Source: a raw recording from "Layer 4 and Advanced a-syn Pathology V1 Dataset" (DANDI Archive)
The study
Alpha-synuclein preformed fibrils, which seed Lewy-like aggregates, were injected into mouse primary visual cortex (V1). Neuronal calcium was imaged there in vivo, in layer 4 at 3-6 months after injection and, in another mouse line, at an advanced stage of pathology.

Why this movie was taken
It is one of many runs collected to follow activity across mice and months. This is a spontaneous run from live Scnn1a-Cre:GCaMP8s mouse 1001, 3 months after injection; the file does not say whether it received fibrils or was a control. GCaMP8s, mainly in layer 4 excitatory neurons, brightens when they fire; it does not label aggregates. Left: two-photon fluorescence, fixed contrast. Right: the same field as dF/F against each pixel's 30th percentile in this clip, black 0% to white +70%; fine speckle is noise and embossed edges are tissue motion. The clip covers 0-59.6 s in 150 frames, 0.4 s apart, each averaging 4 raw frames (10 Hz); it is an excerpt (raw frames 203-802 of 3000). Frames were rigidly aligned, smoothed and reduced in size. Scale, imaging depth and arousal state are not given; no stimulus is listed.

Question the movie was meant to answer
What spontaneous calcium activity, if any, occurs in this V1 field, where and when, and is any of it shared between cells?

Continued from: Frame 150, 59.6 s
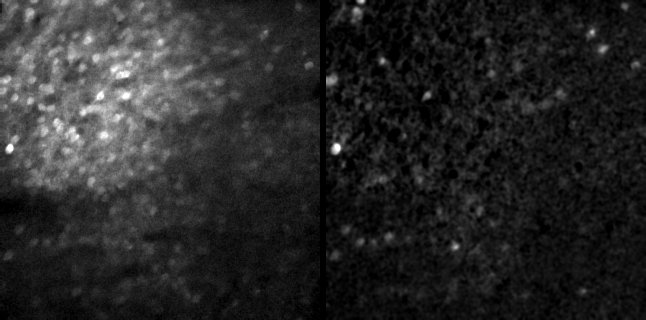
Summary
Layer 4 excitatory neurons usually relay thalamic input and excite one another under local inhibition. Spiking admits calcium, GCaMP8s brightens, and the signal fades as calcium is cleared. Here, a small and changing minority of neurons was active at any moment. About a dozen somata were elevated at 0.0 s. By 9.2 s one dominated, and it stayed high through about 17 s. Others were recruited in loose clusters around 10 and 19-20 s, and most broadly between 27.6 and 29.2 s, when clearly active somata rose from about 6 to 20; they then cleared at different rates. Two neurons surged together at 41.6-42.0 s with several others, were still high at 45.2 s and then faded separately. Little stood above baseline at 56.0 s, before an outer-edge neuron climbed to the strongest signal at 59.6 s. Signal between the cells repeatedly rose and fell by about 10% across the field. Many of these swings, including those at 8.0-9.2, 12.4 and 54.4 s, came while the tissue was still, so shared neuropil activity is their likeliest source. Real tissue jumps occurred near 1-3, 9.6, 22-24, 30, 36.4, 46-50 and 59.6 s.

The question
The movie answers this partly. It clearly shows spontaneous, sparse and largely asynchronous somatic activity in both the bright territory and the dimmer tissue (0.0, 9.2, 22.4, 45.2 and 59.6 s). Sharing between somata is suggested, not proved. The best candidates are the broad recruitment at 28.0-29.2 s, the joint surge at 41.6-42.4 s, a string of somata at 19.2-20.4 s, and two far dim-side cells that were up together at 8.0, 10, 11.6, 28-29 and 35.6 s. The group episodes are single, and over the whole clip the far pair's correlation is weak and partly follows the background. The clearest shared signal is the diffuse one: its fast swings are strongly correlated across the field, resting-bright cell bodies follow them less than the tissue between, and they are unrelated to tissue displacement. A change in overall light level cannot be wholly excluded. One mouse of unknown treatment says nothing about the effect of alpha-synuclein.

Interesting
1. Some neurons kept high calcium for about ten seconds (one from 5.2 to about 17 s, another from 38 to 48 s), far longer than the two-to-three-second decays of others. Repeated bursting is likely; slow calcium clearance is possible, and display saturation limits confidence. Unclipped traces with targeted electrical recording would separate these.

2. Diffuse signal sometimes rose while soma-sized spots stayed dark (8.0, 22.4 and 59.6 s). Neuropil may carry input that leaves many cells subthreshold. Confidence is moderate at 8.0 s, when the tissue was still, and low at 22.4 and 59.6 s, when it moved. A calcium-independent reference label, axial tracking and imaging of thalamic axons would test it.

3. Bright and dim tissue form distinct territories, yet both contain active neurons. Differences in depth, expression or optical access are plausible; altered tissue health is a more speculative explanation. I am confident of the contrast, not its cause. A volume stack, then registered histology for layer markers, GCaMP and phosphorylated alpha-synuclein, would test this, alongside activity rates compared after matching for signal quality.

